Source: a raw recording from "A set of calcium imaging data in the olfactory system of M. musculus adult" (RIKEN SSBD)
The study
The authors use in vivo two-photon GCaMP imaging of sensory neurons, their axon terminals in olfactory bulb glomeruli, and mitral/tufted cells, comparing activity during nasal airflow (natural breathing, artificial sniffing or continuous flow) and during odors at several dilutions.

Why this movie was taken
It is one of many odor trials, not chosen for what it shows. It films the olfactory bulb of a living, tracheotomized mouse with GCaMP3 (brighter when calcium rises) in mitral/tufted cells; that these are dendrites in glomeruli is inferred. Odor: acetophenone, 1:100 inferred from the file name. Artificial sniffing, one cycle per 0.6 s (inferred). Stimulus times are not recorded; onset near 55 s is inferred from sampled trials of the series, offset is unknown. Both panels show the same 509 x 509 µm field. Left: fluorescence, gray. Right: dF/F against the mean of 48-53 s; black no change, red to yellow to white increase, blue to cyan decrease. 88 frames, 0.429 s apart, 3-frame running mean, 39.9 to 77.3 s of an 81 s recording. No motion or bleaching correction; single sniffs are not resolved and flicker may be aliasing.

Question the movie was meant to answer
Does mitral/tufted cell calcium signal change around the odor, and if so where, when and in which direction?

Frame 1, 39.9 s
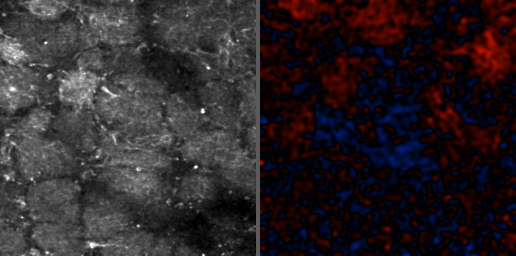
Mitral and tufted cells, the output neurons of the olfactory bulb, are idling under artificially driven airflow, about 15 s before the inferred odor onset. Their GCaMP3-filled dendrites probably form the rounded patches of textured neuropil, tens of micrometres to roughly 100 µm across, which fit glomeruli. Darker gaps separate them, probably periglomerular cell territory and vessels, and thin bright processes cross some borders.

From other work, each glomerulus collects axons from sensory neurons expressing one odorant receptor. Their glutamate excites the mitral/tufted tufts, while periglomerular and short-axon cells inhibit them, so an odor can raise calcium in some glomeruli and lower it in others. Airflow alone can also drive sensory neurons mechanically, giving the output cells a sniff-linked baseline. Acetophenone will test how odor input changes that baseline.

That baseline is uneven. Several glomerulus-sized patches, and one cluster of branching processes, sit slightly above their later 48-53 s reference, while neighbouring central neuropil sits slightly below it; elsewhere the map is fine-grained noise. The patch-sized coherence suggests whole tufts fluctuating together, probably from spontaneous or airflow-driven input, although aliased sniffing or slight tissue movement could contribute. Brighter resting patches may simply hold more GCaMP3, so they need not be more active.

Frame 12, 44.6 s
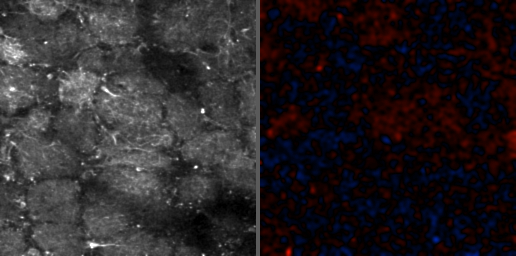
Before the inferred odor onset, the output-cell tufts keep fluctuating, and individual glomeruli do so on their own schedules. The branching processes raised at 39.9 s return near reference within about a second. A narrow glomerulus-like patch beside the large central one stays elevated until about 42.9 s, then fades, while another neighbour rises only briefly around 40.8 s. The central neuropil moves the other way, from slightly below reference to slightly above it by 43.8-44.6 s.

This staggered timing argues against one field-wide airflow or motion signal, though local movement and aliasing remain possible. The roughly 3 s elevation outlasts the averaging and probably reflects sustained or repeated firing. In other work, gap junctions and glutamate spillover synchronize mitral/tufted cells sharing a glomerulus, which could explain whole-patch changes. The opposite swings of neighbours could suggest lateral inhibition, but one coincidence cannot show it. Any odor response must exceed this spontaneous variation.

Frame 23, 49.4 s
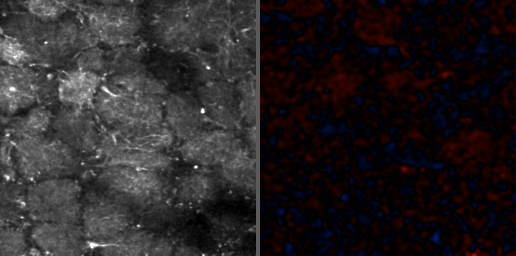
The output-cell tufts are still drifting up and down glomerulus by glomerulus before the inferred odor onset. The large central neuropil loses its small elevation by 45.5 s, sits a few percent below reference from 45.9 to 47.6 s, then recovers. A neighbouring glomerulus-sized patch follows nearly the same course, low from 45.5 to about 48 s and slightly raised by 49.4 s, while the fibrous neuropil near them rises only briefly, near 46.8 s. A small structure at the field edge reaches almost 20% above reference around 45.5 s, then fades unevenly by 48.5 s.

Dips require calcium to fall from a nonzero resting level, so these tufts probably receive tonic, airflow-driven or spontaneous drive that waxes and wanes. Inhibition from periglomerular cells could deepen the troughs, but reduced excitation would look the same. The central and neighbouring patches dip almost together, which weakens the idea that they oppose each other and suggests a shared fall in drive.

The quieter map from 48 s is not evidence of calming, because these frames belong to the reference.

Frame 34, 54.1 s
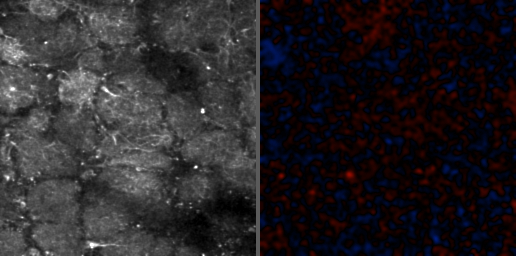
The mitral/tufted tufts have not yet shown an odor-like response and keep fluctuating at low amplitude. The bright, compact glomerulus near the field's centre-left is slightly raised at 49.4 s, falls below reference by 51.9 s, stays low with surrounding neuropil at 53.2 s, and is close to reference again at 54.1 s. The patch above it rises, dips and rises again, so its elevation at 54.1 s looks like recurring drift.

A strongly labelled glomerulus at the field edge is below reference at both 53.2 and 54.1 s. Its tufts may be receiving less airflow-driven excitation or more inhibition from periglomerular cells, though slight focus change could also dim it.

The broader dip spans several glomeruli, suggesting a shared influence such as airflow drive, aliased sniffing or movement alongside the independent drifts noted earlier. With onset inferred near 55 s, these changes are best treated as baseline variability; frames up to 53 s also helped define the reference.

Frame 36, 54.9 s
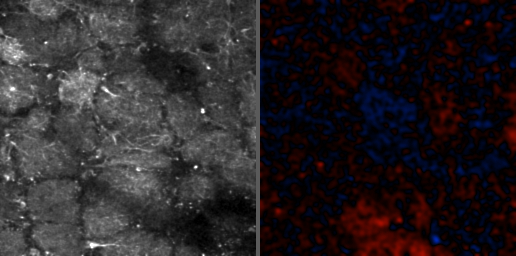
Mitral/tufted tufts near one edge of the field have probably begun responding to acetophenone. Calcium there is near reference at 54.5 s, then by 54.9 s rises by about 10% together across a glomerulus cut off by that edge, its inner neighbour and the dim neuropil beside them. Single patches drifted as strongly earlier, so it is the joint rise of territories that had been quiet, at the inferred onset, that points to odor. The running mean blurs the timing and may mix in the following frame. Receptor-matched sensory axons are probably releasing glutamate there, and the resulting depolarization and firing would let calcium into the tufts. Low resting fluorescence may exaggerate the change in the dim neuropil.

The large central glomerulus and its fibrous neighbour switch from slightly raised at 54.1 s to below reference, which could reflect lateral inhibition through short-axon and periglomerular cells. But the central tufts dipped similarly at 45.9-47.6 s, so this may be drift. The narrow patch beside them began rising by 54.5 s and has fluctuated before. Persistence will be the test.

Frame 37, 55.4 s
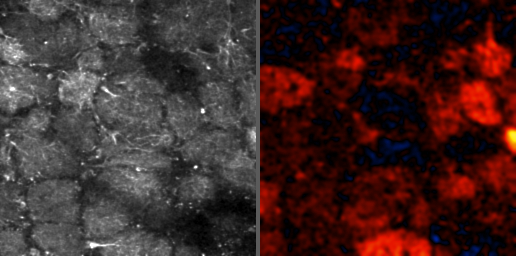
Acetophenone is now probably driving mitral/tufted tufts in several separate glomeruli. Within one 0.43 s step, calcium rises through whole glomerulus-shaped patches: a pair near one side of the field, a larger one on the opposite side, and a small one above the bright compact glomerulus. The strongest rise, to nearly 80% above reference, is in a small structure cut off by the field edge, already faintly raised at 54.9 s. A thin process leaving one of the pair brightens too, probably a dendrite of its output cells. The tufts that led at 54.9 s all keep rising, fastest in the edge glomerulus, which triples its increase, and more slowly in its neighbour and the dim neuropil.

Sharp glomerular borders and brightening in the fluorescence itself argue against motion. Scattered glomeruli fit several receptor types binding a fairly concentrated odor. The weaker rise across much of the remaining neuropil could be broad weak input or out-of-focus signal, but it spares two large glomeruli near one edge, so it is not field-wide.

The central neuropil is back close to reference as excitation spreads, which weakens the case for lateral inhibition, although the fibrous neuropil is still slightly low.

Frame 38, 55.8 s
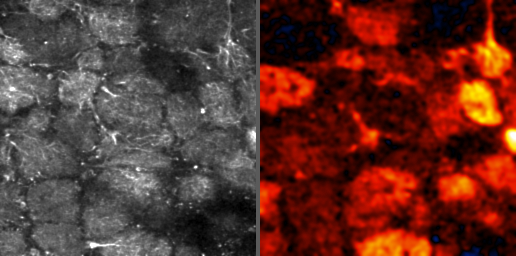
Acetophenone's drive onto the mitral/tufted tufts is strengthening and spreading. The glomeruli already active at 55.4 s climb further, most steeply the oval member of the pair and the edge structure, while other tufts, including those below the fibrous neuropil and one near the opposite edge of the field, join clearly. Sensory axons are probably still releasing glutamate, with calcium accumulating over repeated firing. The running mean smears a sharper rise, so late-joining glomeruli may simply be weaker, not slower.

Calcium also rises along the process leaving the other member of the pair and in a branched structure beside the central glomerulus. These are probably output-cell dendrites, and spikes or passive spread could carry the depolarization beyond the tufts.

The central and fibrous neuropil has lost its dip and stays near or slightly above reference, giving no support for lasting suppression, although out-of-focus signal could mask it. Two large glomeruli near one edge remain almost unchanged, so the response is still selective.

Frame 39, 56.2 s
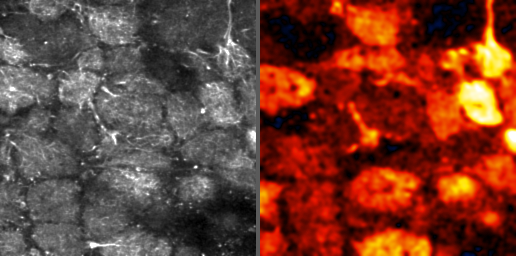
The acetophenone response is still growing, but glomeruli are now moving at different rates. The tufts of the oval glomerulus gain more calcium with each step, almost doubling their increase since 55.8 s, and its narrow neighbour does the same up to a sharp border. Two glomeruli above the central one and a larger one beyond them also rise clearly. By contrast, the large glomerulus at the opposite edge and the edge structure, among the first to rise, add only a little. This weakens my 55.8 s suggestion that late joiners are merely weaker: the oval glomerulus has overtaken several earlier ones, so some tufts probably do respond more slowly, perhaps through lower-affinity receptors or slower build-up of local excitation, while feedback inhibition or sensory adaptation may already be capping the early ones.

The branched structure and the thin arched processes skirting the central glomerulus gain calcium far more than its neuropil, which is itself now weakly raised. They probably belong to output cells driven elsewhere, although averaging over mixed, inactive dendrites could also dilute the central signal. The two large unresponsive glomeruli still stay near reference.

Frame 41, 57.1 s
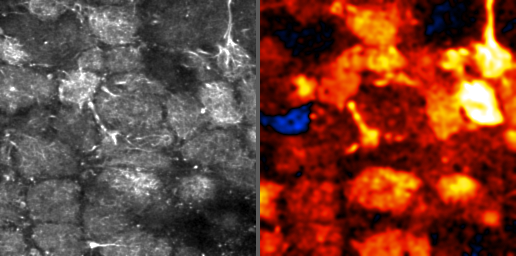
The mitral/tufted response is splitting into three courses: transient, building and suppressed. The large early-responding glomerulus at one side loses most of its calcium rise within about 0.9 s. The patch under the oval glomerulus does the same, from about 40% above reference to about 10%, and the edge structure loses over half. The oval glomerulus is still climbing, while the bright compact glomerulus, barely raised at 56.2 s, joins clearly by 56.7 s. The branched process beside it climbs further, and the central neuropil levels off at a weak rise of about 15%.

Just below the fading glomerulus, another falls below reference across its whole, sharply bounded territory and deepens through 57.1 s. It had risen slightly at 55.4-55.8 s, so even these tufts may have been briefly excited first. This is the best evidence so far for odor-evoked suppression. Periglomerular or short-axon cells could be inhibiting its tonically active tufts, but withdrawn excitation would look similar; its glomerular outline argues against simple motion.

Because odor offset is unknown, the fading could reflect feedback inhibition, adaptation or declining input, although continued growth elsewhere argues against a uniform loss of drive. One inner portion of the fading glomerulus stays high, so it may be a separate small glomerulus or a differently driven tuft.

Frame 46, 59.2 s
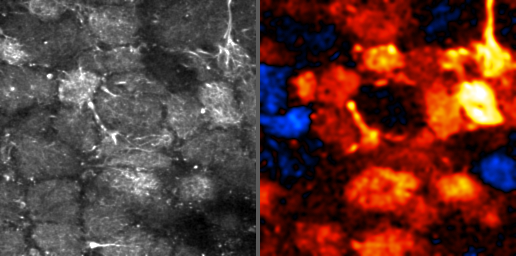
The mitral/tufted response is sorting into sustained excitation in some glomeruli and reversal into suppression in others. The large early responder crosses below reference by 58.0 s and stays there, while its inner portion remains raised though weakening. That sharp boundary supports a separate glomerulus. The patch under the oval glomerulus, also strongly excited at 56.2 s, follows the same path: it passes reference at 58.0 s and is clearly low by 58.4 s. Decay alone would stop near baseline, so these undershoots suggest that inhibition outlasts the excitation, or that adapted sensory axons now supply less airflow-driven input. In other mice, low output-cell calcium was nearly always matched by less glutamate reaching the tufts (PMC8059884), which favours reduced input.

The glomerulus already suppressed falls further and levels off near 20% below reference. The central neuropil loses its weak rise and returns to reference. These staggered onsets could come from recruited inhibition or from adaptation at different rates.

The oval glomerulus, its narrow neighbour and the thick branching process stay strongly elevated, and the fibrous neuropil is still gaining, while several weaker responders subside. Persistent drive or slow calcium clearance could sustain the strong group.

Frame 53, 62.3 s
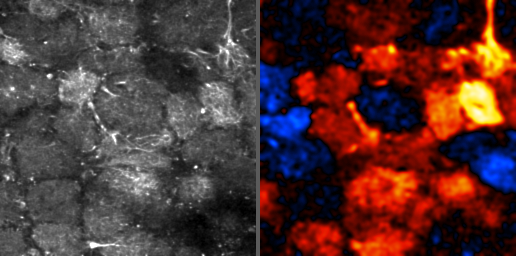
Suppression is now appearing in mitral/tufted tufts that acetophenone had excited only weakly and briefly, while the excited glomeruli slowly lose calcium. The central glomerulus, back near reference at 59.7-60.1 s after its weak early rise, dips again from 60.5 s and stays 3-5% low from 61.4 s across its territory. This outlasts its pre-odor dips, though it is no deeper, so it is probably a late suppression rather than more drift. Neuropil below the early-suppressed glomerulus slipped under reference sooner, near 59 s, and keeps falling; neuropil beside the suppressed patch under the oval glomerulus follows from about 60.5 s.

Adapted sensory axons may be giving these tufts less airflow-driven input, or periglomerular and short-axon cells may be inhibiting them. Bleaching and focus drift contribute little, since two large unresponsive glomeruli stay within a few percent of reference, and one glomerulus near the lower edge even strengthens slightly after 60.5 s.

The oval glomerulus and the thick branching process remain strongest despite fading, and thin processes bordering the central glomerulus stay raised, supporting the idea that they belong to differently driven cells. Offset remains unknown, so weakening drive cannot be separated from adaptation.

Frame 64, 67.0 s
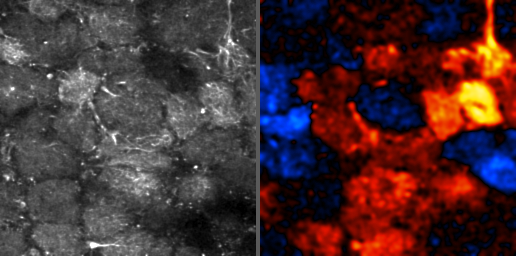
The mitral/tufted network has settled into a slow, patterned decline, with no new excited glomeruli and no abrupt ending. Calcium ebbs gradually in the compact glomerulus beside the central one and in several excited tufts below the fibrous neuropil, and the weak rise in a large glomerulus near the field edge falls almost to reference by about 65 s. The oval glomerulus, its narrow neighbour and the thick branching process lose a smaller share.

The earlier responder that collapsed within about a second at 57.1 s shows that this signal can fall quickly, so the strong tufts probably still receive input and keep firing. That weakens my 59.2 s suggestion that slow calcium clearance sustains them.

The most suppressed glomeruli do not recover, and the neuropil between the oval glomerulus and the suppressed patch under it joins them, deepening from slightly low to about 10% below reference by 65 s. The central glomerulus, shallower near 63-64 s, dips again by 65.3 s. Continuing inhibition or reduced tonic drive would fit. Bleaching or focus drift adds little, because two large unresponsive glomeruli stay within a few percent of reference. No clear odor offset or rebound is visible.

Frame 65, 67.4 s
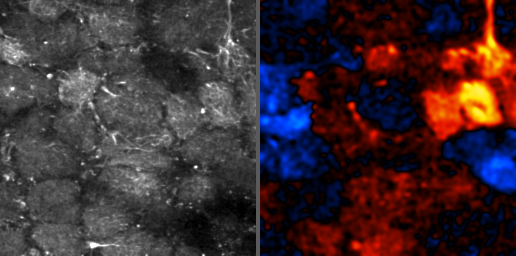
Mitral/tufted calcium now starts to drop across the excited glomeruli, ending the slow decline seen up to 67.0 s. Within one 0.43 s step, the excited glomerulus below the fibrous neuropil and its neighbour toward the oval glomerulus's side lose about half their rise. The compact glomerulus falls almost to reference, and parts of the fibrous neuropil slip slightly below it. The oval glomerulus, its narrow neighbour and the thick branching process begin falling too, but lose only about a tenth of theirs.

Odor may be leaving, with weakly driven tufts losing effective excitation first while strongly driven ones keep firing or simply have more calcium to lose. A brief loss of airflow drive, or added inhibition from periglomerular and short-axon cells, could also do this. The central glomerulus becomes slightly less suppressed as its neighbours fall, which argues against simple dimming and could reflect easing inhibition, although it has wavered before. The most suppressed glomeruli stay low, so recovery is not general. Whether the drop persists will help separate offset from a dip.

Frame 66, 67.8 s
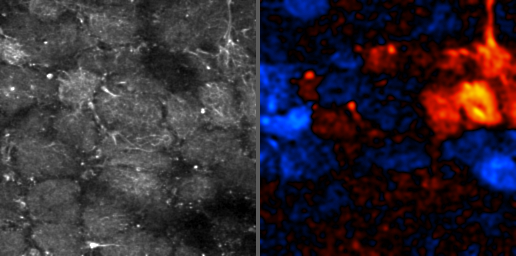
The drop in mitral/tufted calcium is persisting and spreading, so it is more than a one-frame dip and makes odor withdrawal more likely. The excited tufts below the fibrous neuropil, and those near the adjacent field edge, fall to a weak patchwork around reference. The fibrous neuropil and the compact glomerulus now go clearly below it. Such undershoots could reflect lingering periglomerular or short-axon inhibition, or adapted sensory axons giving less tonic airflow drive.

The oval glomerulus, its narrow neighbour and the thick branching process now fall steeply as well, losing a quarter to a third of their remaining rise in this single step. They stay well above reference mainly because they started higher, so their output cells need not still be strongly driven.

The central glomerulus holds at the slightly shallower level it reached at 67.4 s and eases no further, so release from inhibition is neither confirmed nor excluded. Lost airflow drive or a focus shift could contribute to so broad a fall, although the tufts between the compact and fibrous territories stay slightly raised and two large unresponsive glomeruli do not change. The most suppressed glomeruli show no clear rebound.

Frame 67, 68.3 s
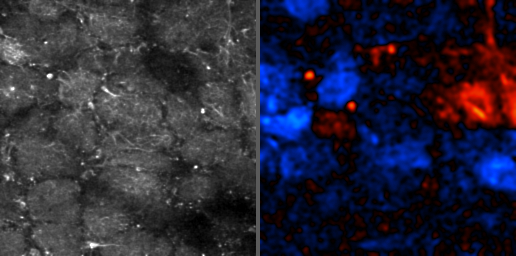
The mitral/tufted tufts most strongly driven by acetophenone are now losing calcium fastest, which makes odor withdrawal the likeliest explanation for the fall that began at 67.4 s. The oval glomerulus halves its remaining rise in one step, dimming in raw fluorescence as well. Its narrow neighbour breaks into weak patches, and the thick branching process and its surrounding arbor fade to a low elevation. Such a fast fall supports the idea that continuing input and firing, not slow clearance, sustained these tufts. They pass half their fall only about 0.4 s after the glomerulus below the fibrous neuropil, so the delay is small and may reflect slightly longer residual drive or more calcium to clear.

The compact glomerulus sinks further, to about 20% below reference, and the branched process beside it crosses below too, while shallower dips spread, so this is not a simple return to baseline. Lingering inhibition or adapted sensory input could explain that; a focus shift could not easily do so while unresponsive glomeruli hold steady. The tufts below the compact glomerulus stay raised, and the most suppressed glomeruli neither deepen clearly nor rebound, while neuropil just under the oval one becomes slightly less suppressed.

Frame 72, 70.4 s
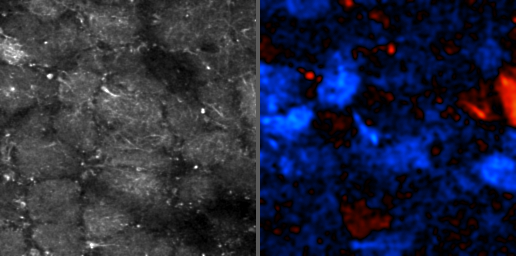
The odor-driven calcium of the mitral/tufted cells has now mostly collapsed, as expected if acetophenone is gone. The oval glomerulus drops steeply until about 69.1 s, then levels off as a weak residue along one streak, probably a dendrite. The thick branching process and its arbor reach baseline by about 68.7 s, and the arbor then dips slightly. The branched process beside the central glomerulus swings from strong excitation to about 25% below reference, matching the compact glomerulus, so these tufts undershoot deeply rather than just relax. A tuft at the field edge beside the oval glomerulus instead gains calcium while its neighbours collapse. That is not slow clearance; its cells are probably still driven or released from inhibition.

The suppressed glomeruli show no clear recovery more than 2 s after excitation faded, which fits lingering inhibition or adapted, weakened airflow drive. Bleaching or focus drift cannot account for the deep dips, since two large unresponsive glomeruli stay within a few percent of reference.

One glomerulus near the lower edge, close to reference at 68.3 s, rises from 69.1 s across its sharply bounded territory, then weakens by 70.4 s. This could be release from inhibition or a return of spontaneous fluctuation; it argues against uniform dimming.

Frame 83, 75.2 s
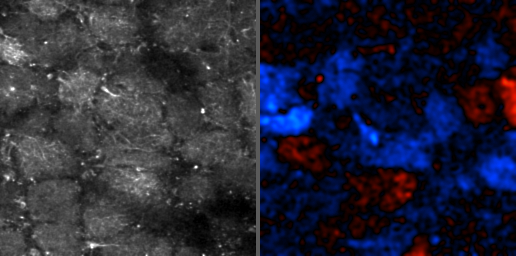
The mitral/tufted tufts are regaining glomerulus-specific activity after the odor response, but unevenly. The compact glomerulus slowly becomes less suppressed from about 72.6 s. The glomerulus just below the fibrous neuropil rises above reference by 73.4 s and stays there. A large glomerulus below the early-suppressed pair starts about 12% low, nears reference around 73.4-74.3 s and is clearly raised by 75.2 s, as its branching dendrites brighten in raw fluorescence.

Release from inhibition or returning airflow-driven and spontaneous input could raise calcium. The staggered timing resembles the pre-odor drifts, so a true rebound is not established. Focus change could contribute, but bleaching cannot explain rises.

The early-suppressed glomerulus does not recover, and the patch under the oval one only begins to ease by 75.2 s, so inhibition or weakened tonic input may persist there. The oval glomerulus's narrow neighbour, strongly excited during the odor, sinks steadily from about 4% to 12% below reference, a slow undershoot of its own. The edge tuft stays raised but is now fading. The oval glomerulus's streak gives way to a faint rise across its territory; it is no larger overall than before, so it only hints at renewed activity rather than leftover calcium in one dendrite.

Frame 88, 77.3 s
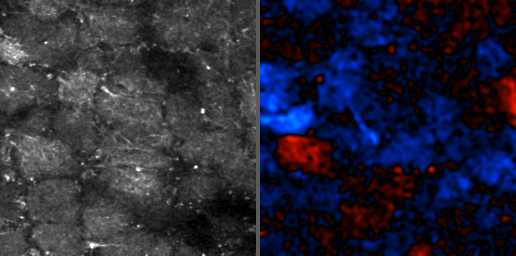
The mitral/tufted network ends the movie active but not back to its pre-odor pattern. Tufts of the large glomerulus below the early-suppressed pair keep gaining calcium until about 76.0 s, then hold, with branching dendrites brightening in raw fluorescence. Their suppressed neighbour stays low across a sharp border, so this is probably renewed local input or release from inhibition rather than focus drift. In a second acetophenone trial of this field, the same glomerulus also rises late, so chance drift is less likely.

The glomerulus below the fibrous neuropil holds until 76.4 s, then fades, and the oval glomerulus's weak rise also dwindles, so the renewed activity I suggested there was not sustained. The patch under the oval one becomes less suppressed by 76.0 s but slips partly back, so its recovery is incomplete.

Early-suppressed tufts remain low about 10 s after excitation began falling, by roughly a quarter in the deepest. Bleaching cannot explain that, because two large unresponsive glomeruli end within about 1% of reference; lasting inhibition or weakened airflow drive could. Overall, calcium changes after the inferred odor onset in both directions, glomerulus by glomerulus.

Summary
Olfactory bulb glomeruli collect sensory axons, which excite mitral/tufted dendrites, while periglomerular and short-axon cells inhibit them. That wiring is known from other work; here only GCaMP3 calcium in the presumed dendrites is seen.

From 39.9 to 54.5 s, glomerulus-sized patches drift weakly up and down, implying nonzero resting calcium, probably from airflow-driven or spontaneous input. From 54.9-55.4 s, calcium rises in several separate glomeruli and spreads to others until about 57 s, along with branching processes. Responses then diverge. A large early responder collapses by 57.1 s and falls below reference by 58.0 s, the patch under the oval glomerulus reverses the same way, a neighbour of the early responder is suppressed from 56.7 s, and the oval glomerulus stays high. The central glomerulus, weakly raised at first, dips from 60.5 s.

After a slow decline, excited glomeruli fall from 67.4 s, the weaker ones about 0.4 s ahead of the oval, and mostly collapse by 69.1 s, probably because odor left. Several undershoot deeply. Some stay low to 77.3 s, while one near the early-suppressed pair swings from suppressed to raised from about 74 s.

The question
Largely answered. Mitral/tufted calcium clearly changes just after the inferred onset, in both directions. Frames at 55.4-59.2 s show sharply bounded increases in many glomeruli, briefly strongest in a small edge structure, then in the oval glomerulus and the thick branching process. Frames at 56.7-62.3 s show decreases in the early-suppressed pair, the patch under the oval glomerulus and, weakly, the central one. Excitation mostly ends at 67.4-69.1 s, but several decreases persist to 77.3 s. The excitation far exceeds the earlier drifts. A second acetophenone trial of this field repeats the onset, the main pattern and the end within a few tenths of a second, so the response is locked to the trial. Two large unresponsive glomeruli stay within a few percent of reference and the tissue does not measurably shift sideways, so bleaching and movement cannot explain the lasting dips. Without recorded stimulus times or a blank trial, odor cannot be fully separated from an airflow change.

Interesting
1. Several glomeruli are excited at 55.4-56.7 s but below reference within a few seconds, most strikingly the large early responder and the patch under the oval one, while others stay excited. Delayed inhibition or receptor-specific adaptation could do this. In other mice, low output-cell calcium nearly always came with less glutamate input (PMC8059884), which favours adaptation. I am confident of the reversal, not its cause. Imaging glutamate release and output dendrites together, with local GABA-receptor block, would separate them.

2. Thin processes beside the central glomerulus gain several times more calcium than its neuropil, which rises only about 15% and is then suppressed; the branched one ends about 20% below reference at 77.3 s. They may belong to a tufted or mitral cell driven elsewhere, or to a sparse subset of local tufts. The contrast is clear, the identity uncertain. Single-cell labelling and tracing through depth would test this.

3. A glomerulus bordering the suppressed pair is excited, then suppressed, then rises again from about 74 s, well after excitation faded. The second trial repeats this late rise, so a reproducible rebound or release from inhibition is more likely than spontaneous drift. I am fairly sure the rise is neuronal, given its sharp border and brightening dendrites, but not of its mechanism. Blank trials, odors of different length and airflow briefly stopped would tell.

